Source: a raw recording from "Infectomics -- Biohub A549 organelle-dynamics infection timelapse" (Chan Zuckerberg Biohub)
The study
The archive collects 3D timelapses of live A549 human lung adenocarcinoma cells carrying fluorescent reporters, with or without flavivirus, on a combined label-free and light-sheet microscope (Mantis). With this marker there are 45 Zika fields (MOI 5, five wells) and 9 uninfected fields (one well).

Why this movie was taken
It is one Zika field of that collection, not chosen for what it shows, so it may be uneventful. Left: fluorescence, green = SEC61B (endoplasmic reticulum), magenta = pAL17 (viral infection reporter). From general knowledge, not the record, such sensors are anchored in the ER and move into the nucleus once cut by the viral protease. Right: label-free phase of the same field, one plane. 57 frames, 30 min apart, 5 to 33 h after infection (taking the archive's 'hours post perturbation' as the first frame); 0.260 µm per pixel. Frame 9 is listed as empty and shown black. Fluorescence is a projection that may not span the full cell depth, reduced in size, gamma 0.7, fixed contrast; bright parts can saturate. Bleaching, drift and focus are uncorrected. Fields of one well may overlap, so they are not independent replicates.

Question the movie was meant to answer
Do the distribution and brightness of the infection reporter, the ER marker and the cells' shape change over this period, and if so when and in which cells?

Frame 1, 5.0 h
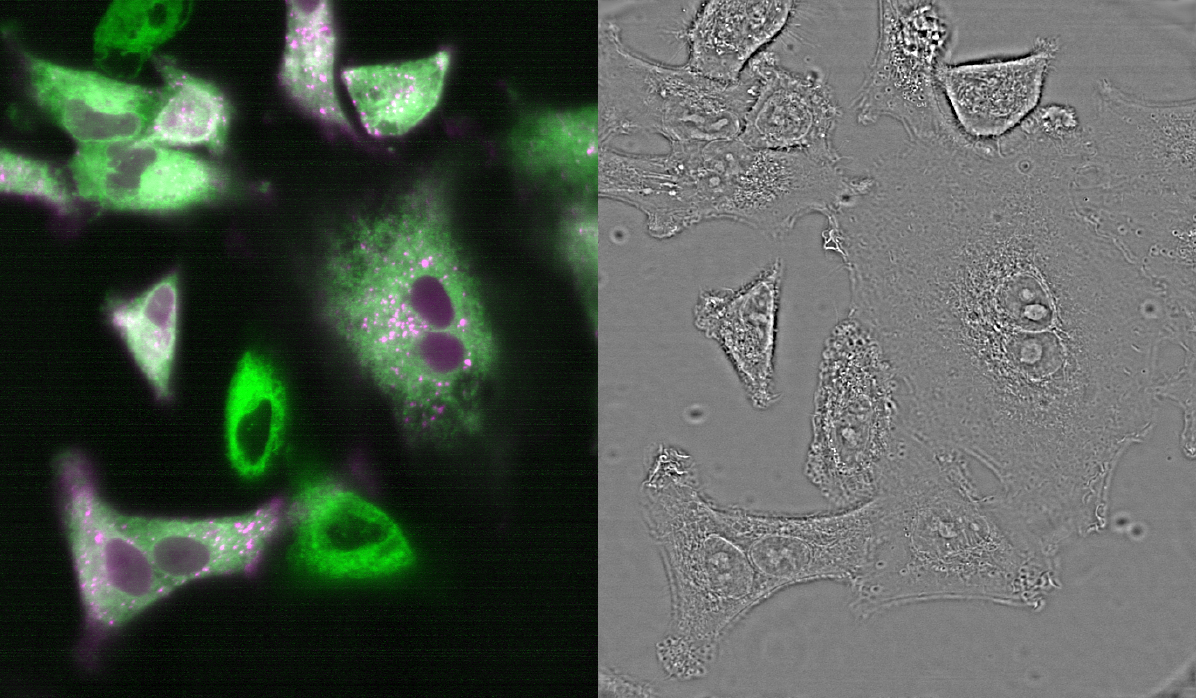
These A549 lung epithelial cells carry two reporters tied to the organelle Zika virus exploits. SEC61B, a subunit of the ER's protein-conducting channel, marks the membrane where flaviviral RNA is translated into one polyprotein. In other work, the viral NS2B-NS3 protease cuts that polyprotein on the ER's cytosolic face, and the membrane is remodelled into replication compartments, often gathered beside the nucleus. pAL17 presumably sits on the ER until the protease releases a fragment that enters the nucleus, as in comparable sensors (PMC12336820), so a rising nuclear signal would report viral protein activity in that cell.

At 5 h the cells look largely intact. They are spread and attached, with nucleoli visible in phase, and the ER of the large, flat binucleate cell forms a fine meshwork thinning toward its edge, without an obvious juxtanuclear mass. Its pAL17 overlaps the ER and also fills puncta, perhaps lysosomes or reporter aggregates. Both its nuclei hold weak pAL17, dimmer than the cytoplasm. Uninfected cells of this collection hold similarly weak nuclear signal, so this is most likely baseline or out-of-focus light rather than early cleavage. Reporter levels differ widely: the elongated neighbour and the cell below it have strong SEC61B but almost no detectable pAL17, so they could be infected without the sensor showing it. Each cell must therefore be judged against its own start.

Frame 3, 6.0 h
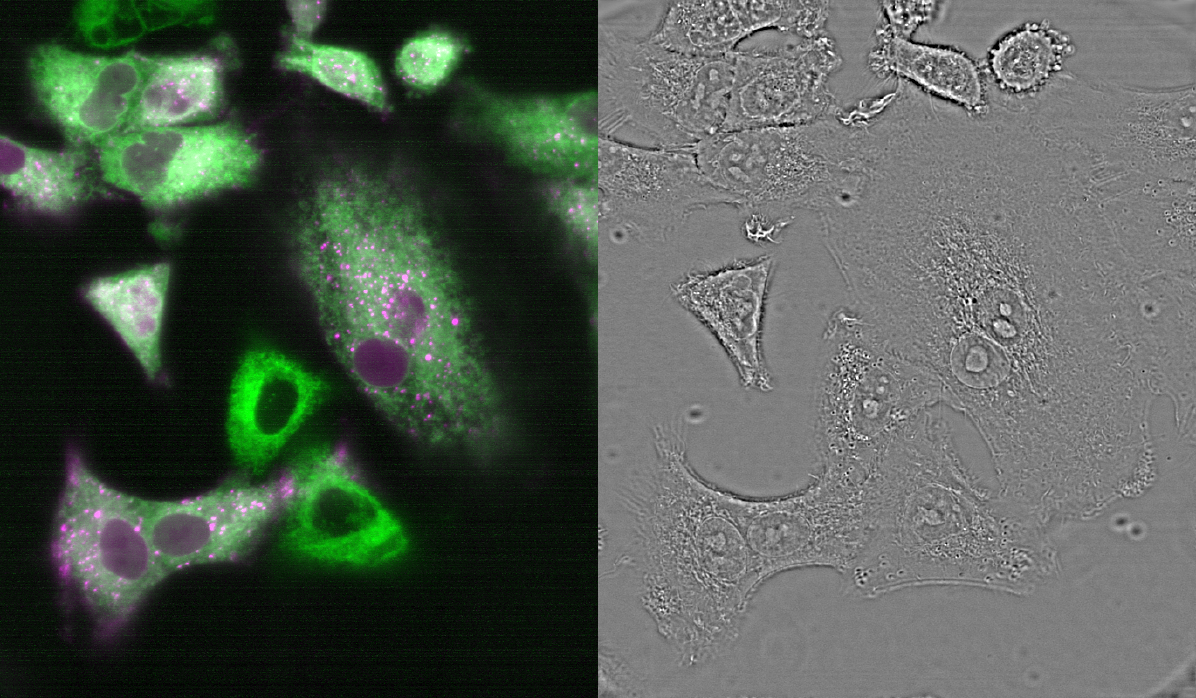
The cells are still motile and probably dividing, with no clear sign that viral protease is releasing the sensor. The angular, thick cell at the top, which showed no distinct nucleus at 5 h, has been replaced by two small round cells pressed together at 5.5 h, each with SEC61B and pAL17. This is best read as cytokinesis, though mitosis itself was not resolved. By 6 h they have separated: one is elongating, while the other stays round with a ruffled or blebbing edge, as respreading daughters often do.

The low, strongly SEC61B-positive neighbour of the binucleate cell broadens and flattens around a clear nucleus. In the binucleate cell, the nuclei shift and the pAL17 puncta that clustered beside them scatter through the cytoplasm. That mobility favours transported vesicles such as lysosomes, but carried aggregates remain possible. Its nuclei stay dimmer than the puncta without a convincing rise, and no ER mass forms beside them.

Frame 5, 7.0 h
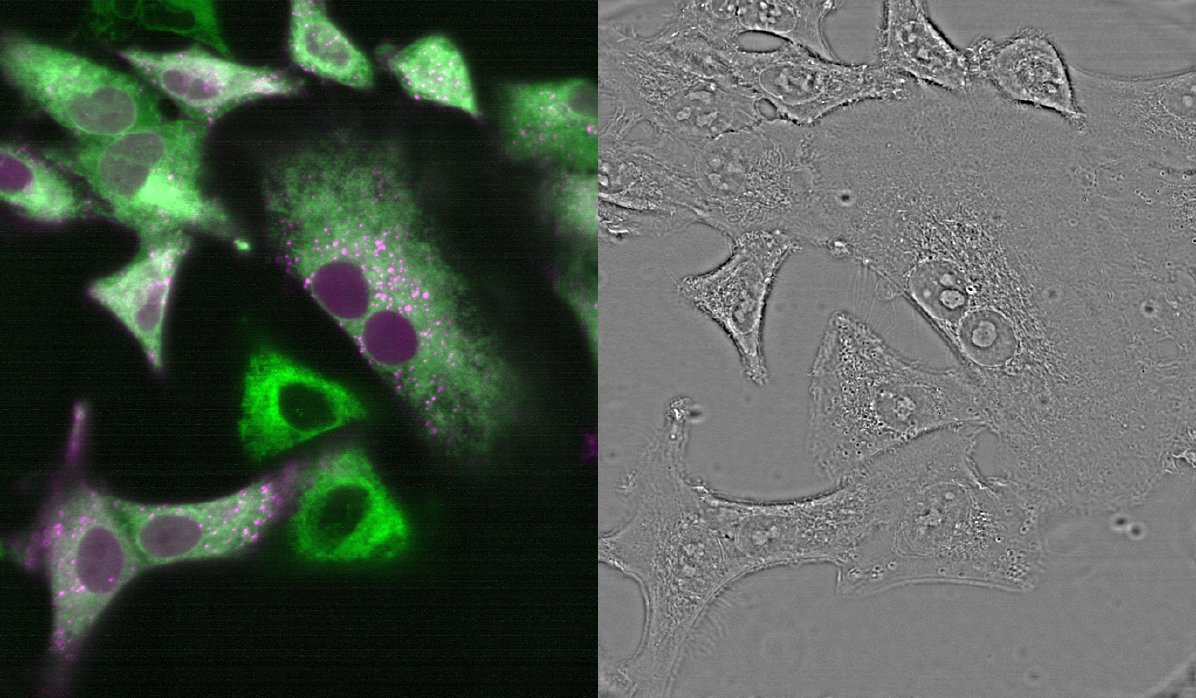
The two presumed daughters keep respreading: the rounder one loses its ruffled edge by 7 h, turns angular and shows a clear nucleus in phase, which supports the earlier reading of cytokinesis. The large binucleate cell repositions its nuclei to its free edge, while puncta stay mostly on the opposite, cytoplasm-rich side. This probably reflects rear retraction or cytoskeletal pulling. Its upper nucleus now matches the lower in pAL17, but ER previously overlapped it, so that evenness is not evidence of fresh cleavage.

One upper-left cell extends a process as its SEC61B-rich patch beside a creased nucleus becomes more compact. Local thickness or crowding of ER during the shape change seems likelier than viral remodelling, though the patch is worth following. In the lower left, a cell draws out a long process rich in pAL17 but poor in SEC61B, suggesting that some sensor lies outside the ER, perhaps at the plasma membrane.

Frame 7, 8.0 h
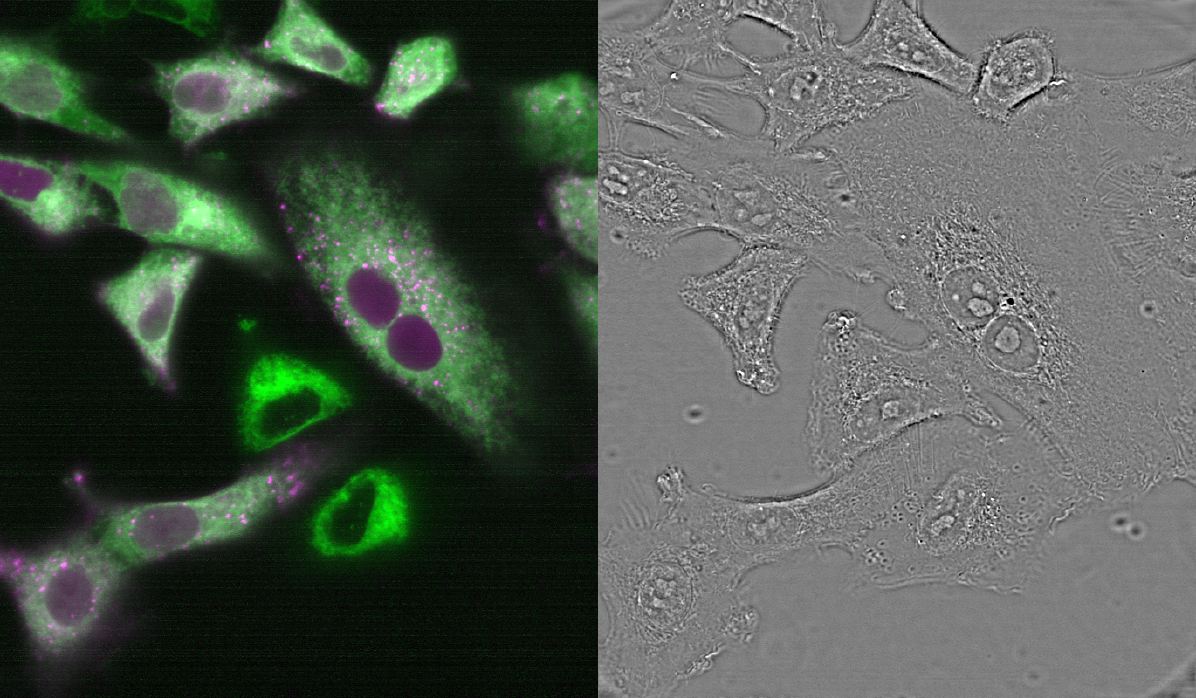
The cells are mainly remodelling for migration, with no convincing sign of sensor cleavage. In the upper-left cell, the nucleus and cytoplasm stretch toward the binucleate cell while its SEC61B patch shrinks to a smaller spot in the nuclear hollow. This favours local ER crowding over a growing viral compartment, although the remaining core still deserves watching.

The binucleate cell moves its nuclei back inward, so cytoplasm and puncta now lie on both sides; their earlier edge position was temporary and need not mean rear retraction. Their pAL17 stays steady. In the lower left, the pAL17-rich process withdraws, leaving a small tip, as its cell shifts away from its neighbour.

The lowest SEC61B-bright cell gathers its visible ER closer around a narrowing nucleus while phase still shows a broad, flat margin. Cytoskeletal pulling or contraction is likely, but early viral remodelling cannot be excluded because its sensor is undetectable. The rounder presumed daughter becomes compact again but retains a nucleus and nucleoli, arguing against renewed mitosis.

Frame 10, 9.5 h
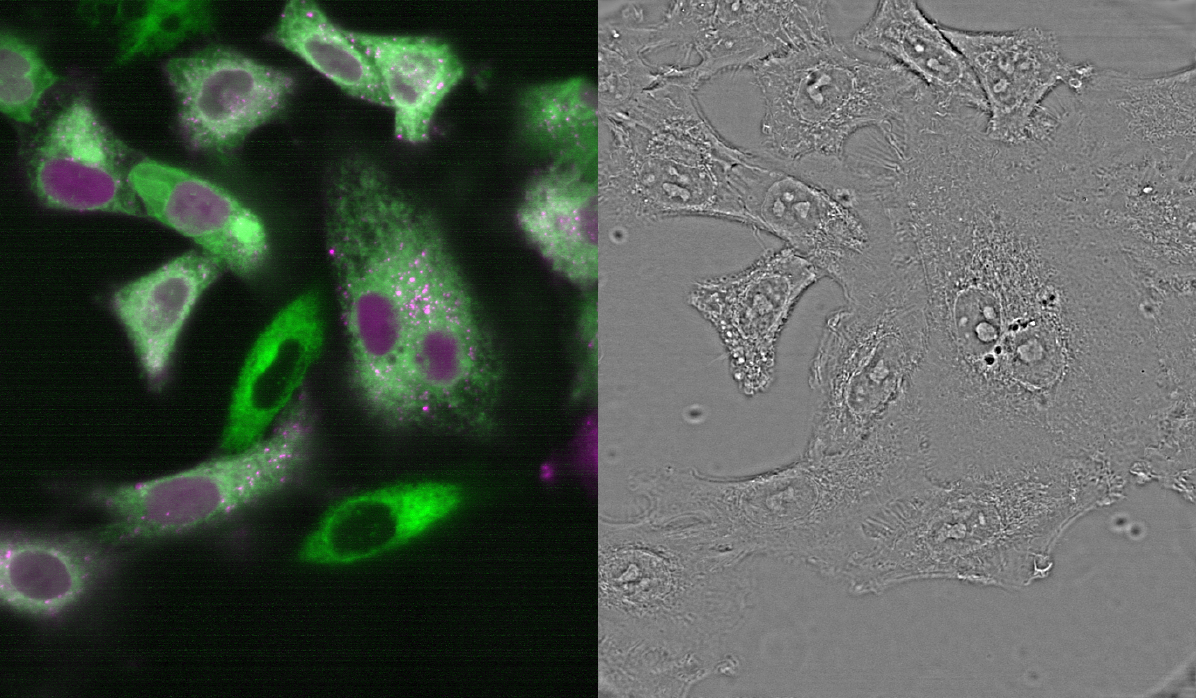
Sensor release probably begins here, in several cells at once. In the binucleate cell both nuclei were clearly dimmer than the cytoplasm at 8 h. By 9.5 h their pAL17 has risen by a third to nearly a half and matches or slightly exceeds its surroundings, although puncta still cluster between them as they move apart. The upper-left cell and its left neighbour also now hold more pAL17 in the nucleus than around it. Uninfected cells of this collection keep their nuclei dimmer than the cytoplasm, so shape alone is an unlikely cause, and viral protease freeing the sensor fits.

The upper-left cell is also concentrating ER beside its nucleus. Its SEC61B patch brightens by 8.5 h and is a compact, rounded mass by 9.5 h, while its long front end retracts. The 8 h note read shrinkage as favouring simple crowding; persistence and brightening now make viral remodelling more plausible, although local thickness in a shortening cell still fits.

The lowest SEC61B-bright cell stretches its ER out again, so its earlier gathering was reversible. The middle one concentrates ER at 8.5 h, then becomes spindle-shaped with a more even ER, consistent with migration. More dark granules appear between the binucleate cell's nuclei in phase, possibly lipid droplets or vesicles. The rounder presumed daughter respreads against its sister.

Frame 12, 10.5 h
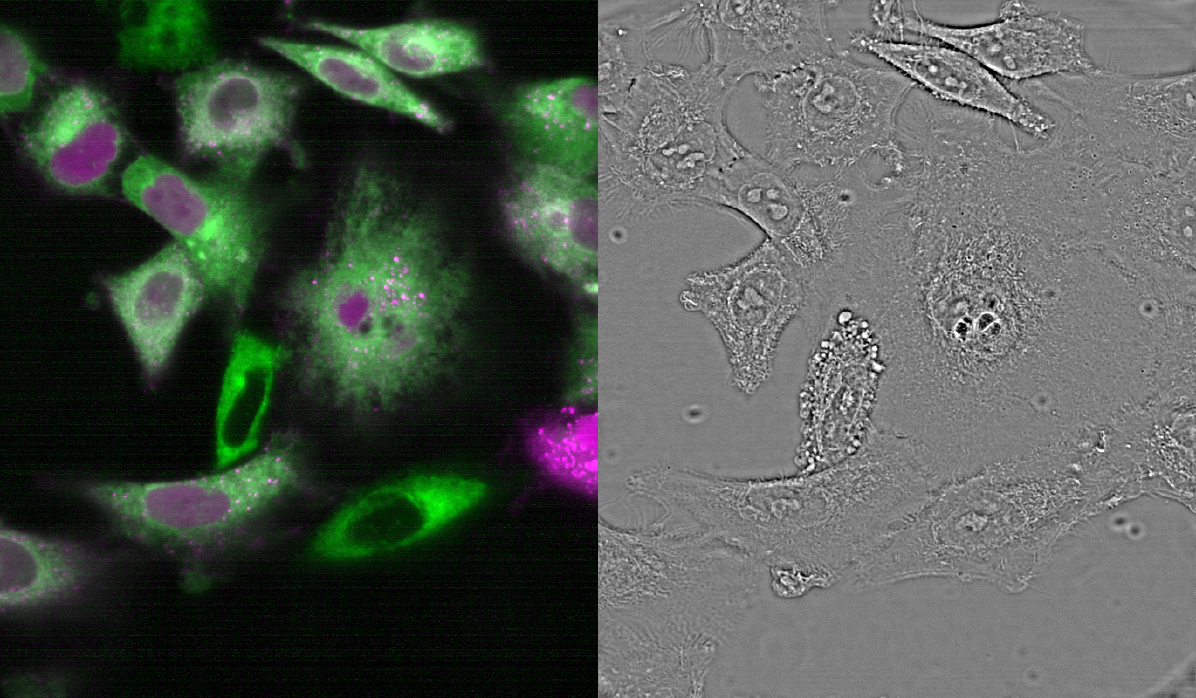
Sensor release continues while cells reshape. In the binucleate cell, the upper nucleus holds about 1.7 times the pAL17 of its cytoplasm by 10.5 h, up from clearly below it at 8 h. The cell respreads its ER radially over much of both nuclei, so their apparent shrinkage need not mean lost pAL17. The left neighbour of the upper-left cell, with dense ER beside an indented nucleus, shows a similar nuclear excess, and the lower-left spindle cell's nucleus is just overtaking its cytoplasm.

The upper-left cell disperses its compact ER mass: it persists at 10 h, then by 10.5 h SEC61B spreads through a broad new extension, leaving only small bright spots. This reversal weakens the viral reading of that mass and fits ER crowding during retraction. Yet its nuclear pAL17 stays high, and in other cells Zika's ER clusters start at several sites before converging (PMC10754076), so the spots are worth following.

The binucleate cell's dark granules have become larger round bodies matching gaps in the ER, probably fused vacuoles or lipid droplets. The middle SEC61B-bright cell contracts and by 10.5 h is fringed with blebs. Its nucleus remains outlined, so contractile blebbing, early rounding or early death are all possible. The presumed daughters elongate side by side, while a pAL17-rich, SEC61B-poor cell moves in from the right edge.

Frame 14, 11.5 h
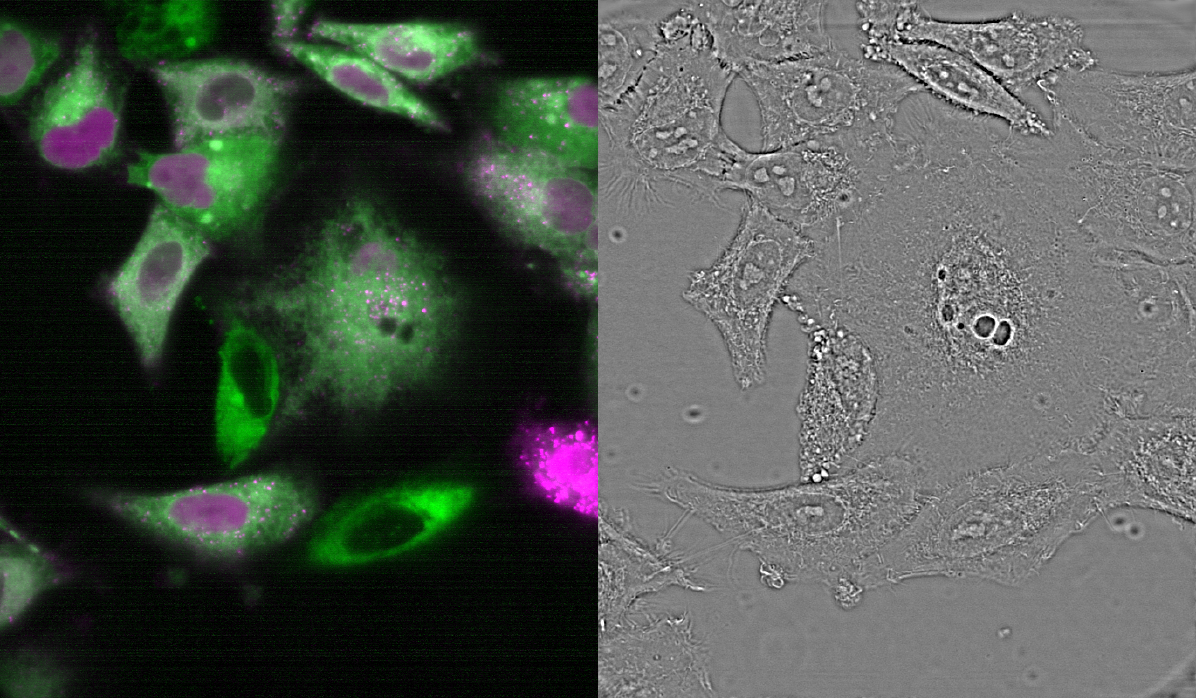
The cells are mostly reversing shape changes, while the binucleate cell enlarges its round bodies. Two now stand out in phase as smooth-walled bodies that match sharp gaps in both SEC61B and pAL17. Large vacuoles look likelier than dispersed granules, though lipid droplets remain possible. Zika causes ER-derived vacuoles in some other cells, but no distinct SEC61B rim supports that origin here. Its ER covers both nuclei at 11 h. One nucleus reappears by 11.5 h with more than twice the pAL17 of its surroundings, even under ER, so the dimming was overlap and the sensor released earlier is still in the nucleus.

The middle SEC61B-bright cell loses most side blebs, broadens and leaves a beaded strand, arguing against the early death I allowed at 10.5 h and favouring contraction and retraction.

The upper-left cell regathers ER against a newly indented nucleus, so that crowding recurs. Its left neighbour and the lower-left spindle cell strengthen their nuclear pAL17, the spindle cell to about 1.6 times its cytoplasm from 0.7 at 5 h. Both nuclei also changed shape, but compaction alone would not reverse the balance between nucleus and cytoplasm, so gradual cleavage is the likelier cause.

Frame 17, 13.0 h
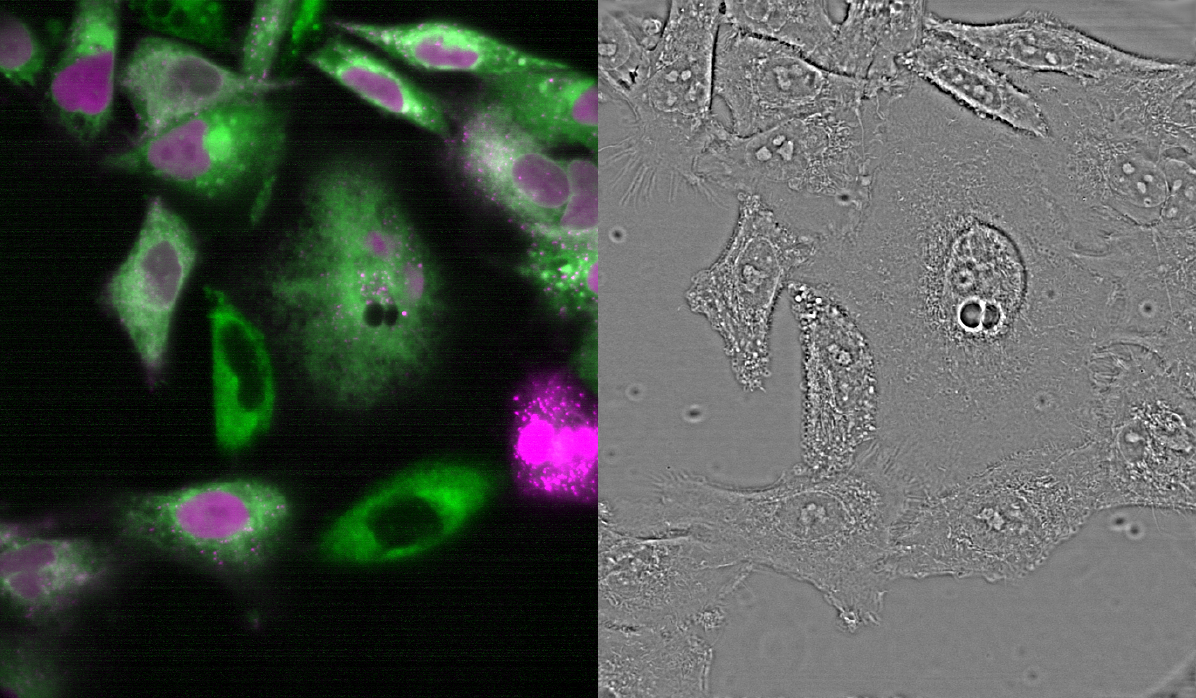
Sensor cleavage is now the best reading in several cells. In the lower-left spindle cell, the nucleus rounds up and looks larger, yet its pAL17 grows to more than twice its 5 h level while the surrounding cytoplasm dims and looks more purely SEC61B-positive. This weakens the compaction explanation and fits pAL17 moving from ER to nucleus, though the cell also withdraws its long process and may be thicker. Both presumed daughters show stronger nuclear pAL17 as the upper one elongates. The pAL17-rich cell at the right edge shows the brightest nuclear region of all; it exceeds the display range, so it cannot be ranked further.

The upper-left cell regathers a bright ER mass in its nuclear hollow as its left edge retracts, so the mass still follows shape changes. Its left neighbour keeps its strong nuclear pAL17 and develops small gaps in the ER, possibly early vacuoles.

The binucleate cell keeps its two large bodies pressed together without fusing, while smaller ones become less distinct. Its second nucleus reappears, supporting ER overlap as the cause of the earlier dimming, and its visible upper nucleus holds about three times the pAL17 of its cytoplasm. The middle SEC61B-bright cell remains spread, further against early death.

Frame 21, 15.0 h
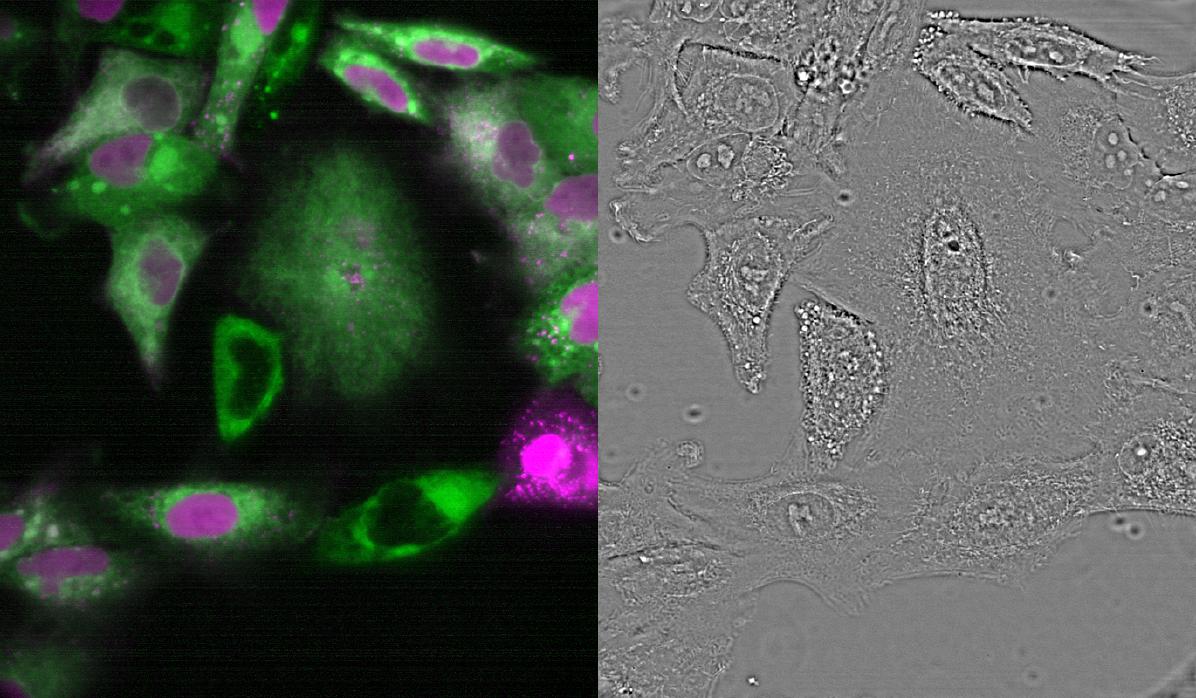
The binucleate cell clears its large round bodies rather than accumulating them: one shrinks by 13.5 h, the other by 14 h, and neither is evident by 14.5 h as ER fills the gaps. Such rapid loss favours fluid-filled vacuoles that emptied or were resorbed over lipid droplets, and argues against progressive virus-induced vacuolation. Its pAL17 puncta gather where the ER radiates outward, probably at the microtubule-organising centre. Its nuclei stay brighter in pAL17 than the cytoplasm up to 14 h, then fade under spreading ER; they have probably slipped below the imaged depth rather than lost sensor.

Sensor release looks more likely in the lower-left corner cell, whose creased nucleus elongates and gains pAL17 as its cytoplasm becomes more SEC61B-dominated. The neighbouring spindle cell and the presumed daughters hold their strong nuclear signal, whereas two cells on the left still have weak nuclear pAL17, so the cells are not changing together. A second spindle-shaped cell enters at the top with pAL17 in its nucleus and dense ER beside it. A refractile cluster of rounded bodies with no reporter signal drifts in over it from 13.5 h, possibly the remnant of a dead, unlabelled cell.

The lowest SEC61B-bright cell gathers ER on one side of its nucleus by 15 h. This may be viral remodelling, but similar masses have dispersed before.

